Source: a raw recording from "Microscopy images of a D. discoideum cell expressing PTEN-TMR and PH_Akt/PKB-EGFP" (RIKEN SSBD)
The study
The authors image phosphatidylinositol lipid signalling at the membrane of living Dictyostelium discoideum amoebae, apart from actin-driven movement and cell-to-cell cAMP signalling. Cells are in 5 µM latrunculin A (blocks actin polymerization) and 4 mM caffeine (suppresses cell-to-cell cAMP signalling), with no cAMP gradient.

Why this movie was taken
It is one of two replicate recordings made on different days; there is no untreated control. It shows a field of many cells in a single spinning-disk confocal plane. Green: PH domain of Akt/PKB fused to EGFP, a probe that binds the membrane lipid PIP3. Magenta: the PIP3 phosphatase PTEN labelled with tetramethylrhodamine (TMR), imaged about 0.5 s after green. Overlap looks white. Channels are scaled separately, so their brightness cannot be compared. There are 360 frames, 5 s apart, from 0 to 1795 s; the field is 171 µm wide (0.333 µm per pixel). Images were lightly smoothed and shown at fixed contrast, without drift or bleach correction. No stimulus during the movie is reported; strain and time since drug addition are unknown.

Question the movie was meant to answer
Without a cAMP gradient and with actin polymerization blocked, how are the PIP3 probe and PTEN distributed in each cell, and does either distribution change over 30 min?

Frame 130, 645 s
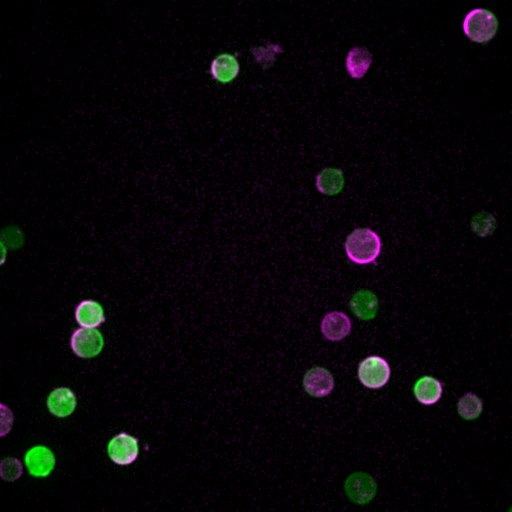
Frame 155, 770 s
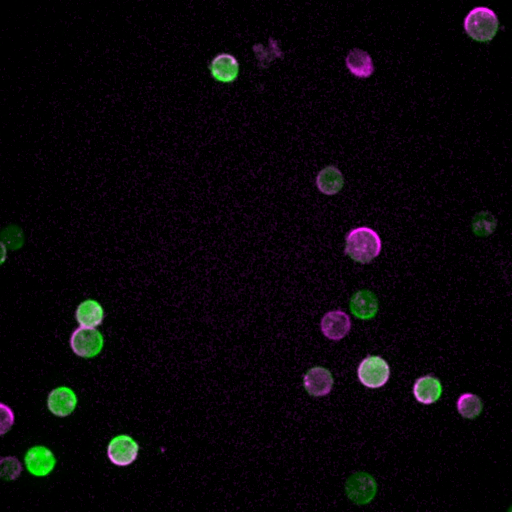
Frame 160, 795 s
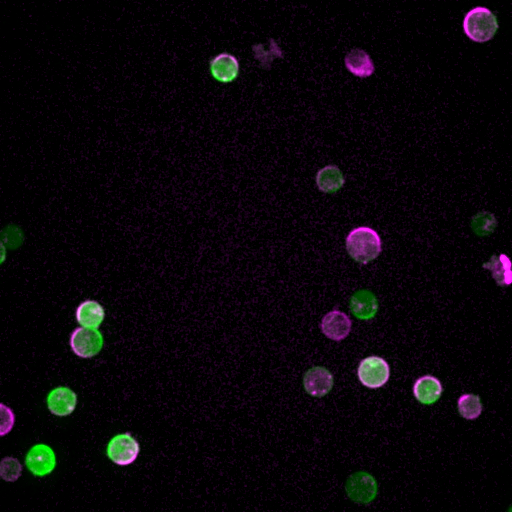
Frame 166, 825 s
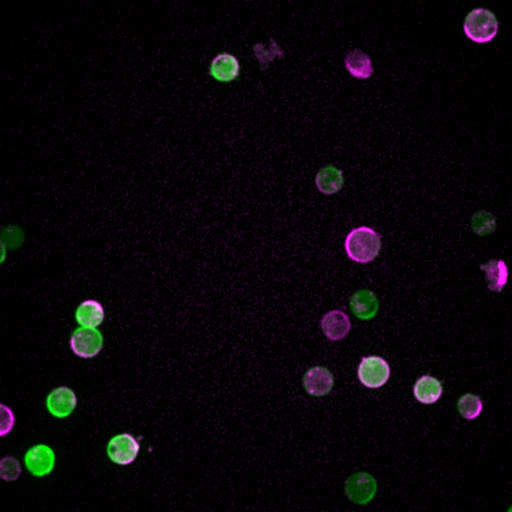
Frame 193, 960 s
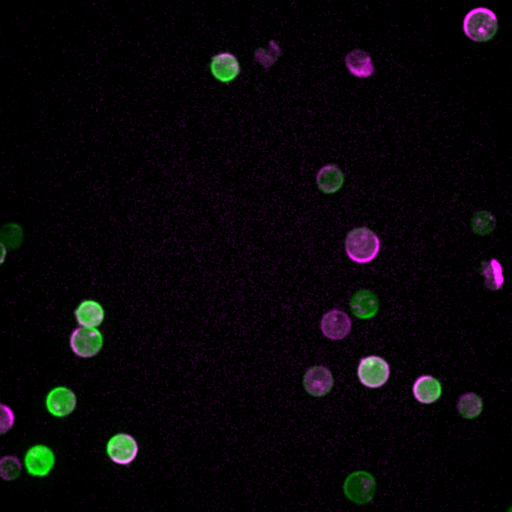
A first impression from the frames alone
Small surface nubs seem to favour the PTEN-depleted side although actin assembly is blocked. Seen: small nubs or edge irregularities lie away from the PTEN crescent in many sampled frames: right side with PTEN on the left (460, 560, 870 s), top or upper right with PTEN at the bottom (920, 1025 s), bottom with PTEN at the top (795, 1175 s), lower right with PTEN at the upper left (1585 s). Exceptions, with nubs in or next to PTEN, occur near 135 and 645 s. Inference: the PIP3-side membrane may detach from the cortex more easily, or latrunculin may leave a little local actin assembly. The lipid pattern would then still affect surface mechanics. Nubs carrying PTEN are easier to see against a dim rim, so detection bias is a real risk.

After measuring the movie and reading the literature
Surface nubs are real; side preference is unproven
Small bumps do appear on these drug-rounded amoebae, but of 529 bump events in eight cells only 154 lay on the PTEN-poorest third of the edge, no more than chance, and the cell that prompted the idea shows at most a weak lean.

The decisive tests cannot be run: there is no neutral membrane dye, actin probe or untreated control. What can be tested is where the nubs lie relative to PTEN.

In Dictyostelium rounded by latrunculin, PTEN forms a crescent that travels round the cell, with the PIP3 probe largely opposite. The first reader saw small nubs on the largest PTEN-rich cell and thought they favoured the PTEN-depleted side.

The nubs are real: short knobs or threads, usually carrying PTEN and often seen in green too.

A general preference is not found. I unwrapped cells through all 360 frames and compared nub positions with flanking PTEN, using time-shifted PTEN as the null. Of 529 events in eight cells, 154 lay in the PTEN-poorest third, 195 in the middle and 180 in the richest; three replicate cells gave 29/31/22. The named cell gave 33/32/28. Injected nubs were recovered evenly, and an injected population wholly on the depleted side was detected at once.

Some results go the other way. Within the reader's frames 93-318 the named cell leaned to the depleted side, 20/16/13 (p 0.055). Its lowest, rim-hugging bumps leaned more clearly: 13/10/5, or 11/9/5 without frames 270-326. Rim-hugging green bumps leaned in three of seven cells, 95/92/69 pooled; correcting for local rim green did not remove the named cell's lean. Two-channel rim bumps in the six other cells did not lean, 41/52/46. These p values are uncorrected across many scores, so I leave about one chance in five for a weak effect.

The display helps create the impression. This is one confocal plane, smoothed, gamma-adjusted and clipped, with saturated pixels in the crescent. Scored by the visible PTEN edge, bumps look one-sided (100/24/0), but identical injected bumps are recovered 58%, 6% and 0%. A faint hollow vesicle, about 3 um across, also sat at the right/lower right from about frame 278 to 318; cited frame 318 shows its neck. Nine of the 28 strongest rim peaks are there, but a lean of 18/13/12 exists before it. That visibility misled the reader is inference.

The mechanism is untested. The nearest paper opened points the other way: PI3K-null Dictyostelium fragments bleb more and PTEN-null less (PMC4552846). Residual actin remains possible (PMC3199247). The probable source paper could not be opened. My own early score suggested the opposite bias, but it was circular.

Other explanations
1. A true but weak preference for PTEN-depleted membrane, in this cell or for the smallest bumps (about 22%). For: 13/10/5 and 24/13/12 in the named cell, 95/92/69 pooled green. Against: 154/195/180 for protruding nubs; two-channel rim bumps 41/52/46 in six other cells; many thresholds tried. The green probe binds PIP3, so it is not a neutral outline; that PIP3 explains the green lean was tested by regression and not shown.
2. Easier membrane-cortex detachment on the PIP3 side as the cause (about 4%, needs rival 1). Untested: no cortex or neutral membrane marker. Against: PI3K-null Dictyostelium fragments bleb more, PTEN-null less, and PIP3 did not localize to blebs (PMC4552846).
3. Local actin left under 5 uM latrunculin as the cause (about 4%, needs rival 1). Untested: no actin probe. PMC3199247 reports rudimentary actin waves in some cells at 2 uM.
4. The opposite preference, PTEN-rich side (about 4%). Ranking PTEN at the nub suggested it (123/185/231 of 539, z +6.7), but flanking rim gave 154/195/180, so the first score was circular. One cell (180,330) even reversed, to 20/12/7.

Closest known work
Nearest opened: PMC4552846 (passages): Dictyostelium blebbing depends on inositol lipids; PI3K-null blebs more, PTEN-null less, PIP3 not localized to blebs. Same: lipid state versus surface protrusion. Differs: cut fragments with active myosin, no latrunculin, whole-cell genotype; its direction opposes the reader's inference. What would be new is a local lipid-to-nub link without actin assembly, which is not established here.
PMC8479871 (passages opened): under latrunculin and caffeine, curvature at the contact perimeter pins PIP3 domains. Differs: substrate edge, and curvature acts on lipid.
PMC3199247 (passages opened): circulating PTEN crescents under latrunculin; rudimentary actin waves in some cells at 2 uM. Nubs not in the passages read.
PMC6432713 (passages opened): Ras/PIP3 waves with the same two drugs at the same doses. Nubs not in the passages read.
PMC5532237 (not opened, search opening only): bleb sites predicted from geometry.

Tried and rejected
PTEN half-maximum edge: rejected, near-total detection bias. Green half-maximum edge: leaned to PTEN-rich membrane (27/61/57) but recovery uneven, 0.21/0.43/0.48. Inner magenta alone: leaned to PTEN-rich membrane (46/62/65), rim noise uneven. PTEN ranked at the nub: circular (a check vs 20). Green/rim-green ratio: not relied on, uneven recovery. My idea that the rim-hugging green lean is just PIP3 brightness: not supported by regression. One Fig1C cell lost tracking in 80 frames and was dropped. Viewing crops in checks missed or cut off the intended cell; no conclusion rests on them.
Not possible here: scoring with a neutral membrane dye, an F-actin probe, a higher latrunculin dose or an untreated control; a blind human score was not done.

